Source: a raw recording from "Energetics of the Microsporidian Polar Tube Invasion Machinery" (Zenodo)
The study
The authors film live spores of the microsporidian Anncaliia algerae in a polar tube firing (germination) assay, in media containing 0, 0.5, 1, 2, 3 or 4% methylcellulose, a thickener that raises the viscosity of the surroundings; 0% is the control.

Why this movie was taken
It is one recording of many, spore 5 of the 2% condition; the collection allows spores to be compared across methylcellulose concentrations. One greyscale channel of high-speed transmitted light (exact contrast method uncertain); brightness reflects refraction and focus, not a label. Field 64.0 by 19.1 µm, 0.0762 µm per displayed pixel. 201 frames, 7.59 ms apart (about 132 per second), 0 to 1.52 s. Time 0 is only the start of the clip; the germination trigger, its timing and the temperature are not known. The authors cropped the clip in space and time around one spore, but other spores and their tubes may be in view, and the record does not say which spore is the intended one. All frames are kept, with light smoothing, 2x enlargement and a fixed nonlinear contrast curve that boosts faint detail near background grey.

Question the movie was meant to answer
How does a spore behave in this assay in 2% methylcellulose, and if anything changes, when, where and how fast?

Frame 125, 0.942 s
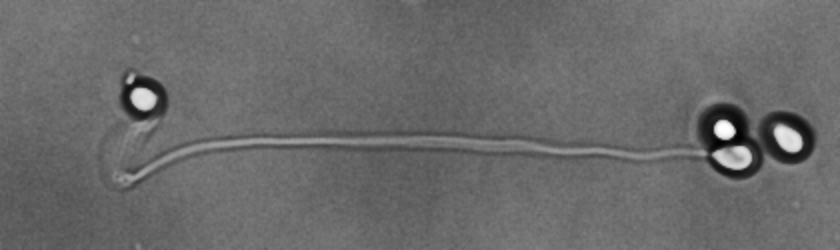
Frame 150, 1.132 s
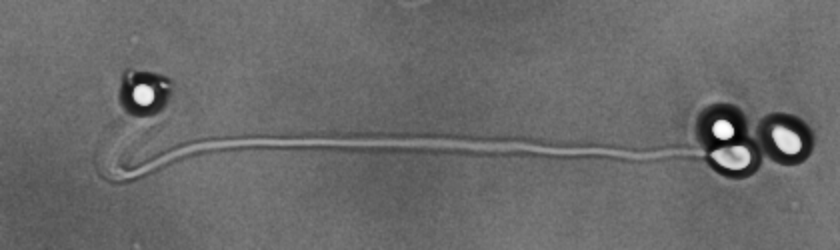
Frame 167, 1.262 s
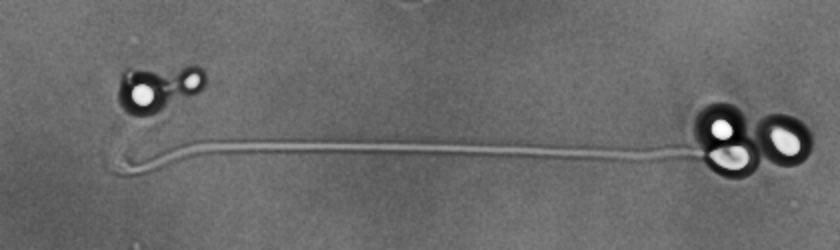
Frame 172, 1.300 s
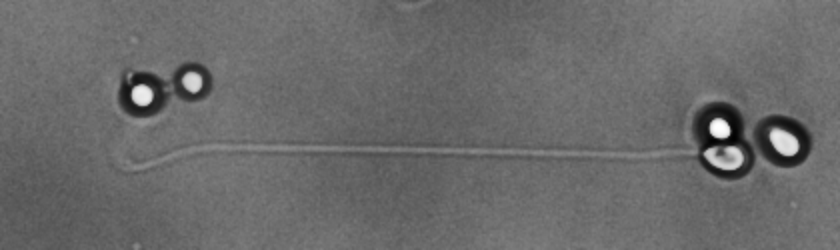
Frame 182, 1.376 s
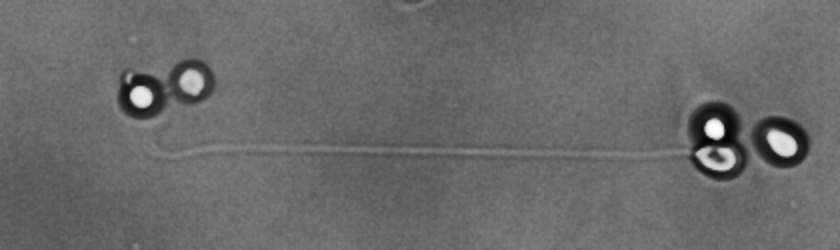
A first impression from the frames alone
The tube straightens for about 0.3 s before cargo bursts out. Seen: bends that had stayed fixed since firing flatten from about 0.95 s, and the tube is nearly straight by 1.254-1.262 s, while the bead first appears at 1.239 s. Inference: much of the straightening precedes release, so it cannot be only post-release shortening. Dense cargo filling and pressurising a tube whose tip is still closed would stiffen it and could lead to tip opening. The alternative is purely mechanical: the distal loop is caught under the solitary spore and pulls the tube taut.

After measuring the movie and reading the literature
Tube's small bends flatten suddenly at cargo release
In all three filmed parasite spores that visibly delivered their cargo, the small bends of the fired tube flattened suddenly within a frame of the cargo appearing, while a slower, partial straightening that begins earlier also happens in tubes that deliver nothing during the clip.

First, what cannot be settled: cargo is unlabelled and force and depth are unmeasured, so what fills or pulls the tube is inference.

A microsporidian spore fires a thin tube, waits, and then delivers its contents as a bead at the far end. The first reader saw the tube straighten for 0.3 s before the bead and proposed that cargo was filling and stiffening it. The pixels show two processes.

A broad bow fades from about 0.60 s, not 0.95 s; 45% is lost before the claimed start, 27% in the window and 28% from then through release. Short bends behave differently: 10% of their loss falls in the window and 69% at release. The frames described as straight before release come 2-3 frames after the bead. The share lost before release depends on the baseline: 31-38% with quartic or sixth-order fits, 66-71% with a cubic.

The step begins within one frame of the bead in 3 of 3 releasing movies: 2% spores 5 (the main movie) and 4, and control spore 7. In spore 4 it starts one frame early in every setting. It is absent in 2 of 2 movies with no detached bead by the end, 2% spores 2 and 7, although both flatten slowly. One trace failed. So slow flattening does not need release, and the step does not need an obstacle.

After release, the fired spore moves toward the tip beyond its earlier drift in 3 of 3 movies: 0.124, 0.083 and 0.075 um in 5 frames, while unfired references stay within 0.014 um. I infer tube contraction or tension, but I did not track the distal anchor, and by 35 frames the main movie's unfired neighbour had also shifted 0.26 um, against 1.20 um.

Measurements that leave room for filling: some short-bend loss precedes release in all three (8-13% in spore 4, 31-42% in the others), and proximal contrast rises slowly in the main movie, which focus could explain. The spores without a bead might release later. In the main movie the loop also pushes a neighbouring spore, so some mechanical pull is plausible there.

The movies are single-plane 2D crops. Tilt could mimic part of the slow bow; it is unlikely to produce a step timed to the bead in three movies and missing in two.

The nearest paper opened, PMC7526891, already states in a legend that waveform amplitude falls as cargo emerges, and cites an earlier note. The source-paper passages I read measure no tube shape. What is left is timing and the two-stage split, from three spores: modest interest.

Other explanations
Cargo filling and pressurising a closed tube (about 0.1-0.15). The decisive test, labelled cargo, cannot be run here. Against: slow flattening also occurs in 2 of 2 spores without a detached bead by clip end; short bends lose only 10% in the claimed window; tube contrast in MC2 spore 4 is flat at 34.1-34.6 in frames 270-282. For, or not excluded: 31-42% of short-bend loss precedes release in the main movie and 0% spore 7 (8-13% in MC2 spore 4), and main-movie proximal contrast creeps from 22.6 to 28.3 (frames 86-164), which focus or tilt could also give. The two spores without a bead may be filled but not yet released.
Distal loop caught by the solitary spore (about 0.2 as a contributor to the slow bow here). For: the loop reaches that spore near 0.6 s, when bow decay starts; the spore is then pushed about 0.6 um and the elbow moves 1.5 um away from the fired spore. Against as a general cause: tubes with no spore in the way flatten too. Not needed for the step.
Drift, focus or tracking artefact: about 0.1 for the slow bow, below 0.03 for the step.

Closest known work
PMC7526891 (opened in passages), same lab and species. Its Figure 4 legend says that as cargo emerges from the distal end the waveform amplitude is reduced, 'as has been previously noted', citing Frixione 1992 (not opened; not found in searches). It also gives 3% shortening of the A. algerae tube 3 s after cargo release. Same: the release step itself. Left as new: frame-level timing, absence of the step in two spores without a bead, and its separation from a slow relaxation. PMC10931468 (opened in passages): V. necatrix tube shortens after cargo emergence. PMC10942582 (opened): cargo expulsion by buckling. PMC10468886 (opened in passages): review, tube shortens once sporoplasm is released. PMC10381864 (opened in passages): nothing on straightening returned. PMC10865828 and PMC10229552: seen in searches only.

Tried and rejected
Onset at 0.95 s: rejected. Straight before the bead: rejected for short bends; kept in part for the broad bow. Snagging as the sole cause: rejected for the step, seen in 2 tubes with no spore in the way. Rising contrast as proof of filling: confounded by focus. First MC2 spore 2 trace jumped to another object after frame 160; a narrower strip fixed it. MC1 spore 2 trace was captured by other objects and not used. 0% spore 7 crosses focus in mid-tube, so its excess length is noisy and was not used. MC2 spore 7 has a bright tip and MC2 spore 2 a branched bright tip late in the clip, so later release cannot be ruled out. Not run: labelled cargo, force, 3D shape, tracking of the distal anchor.

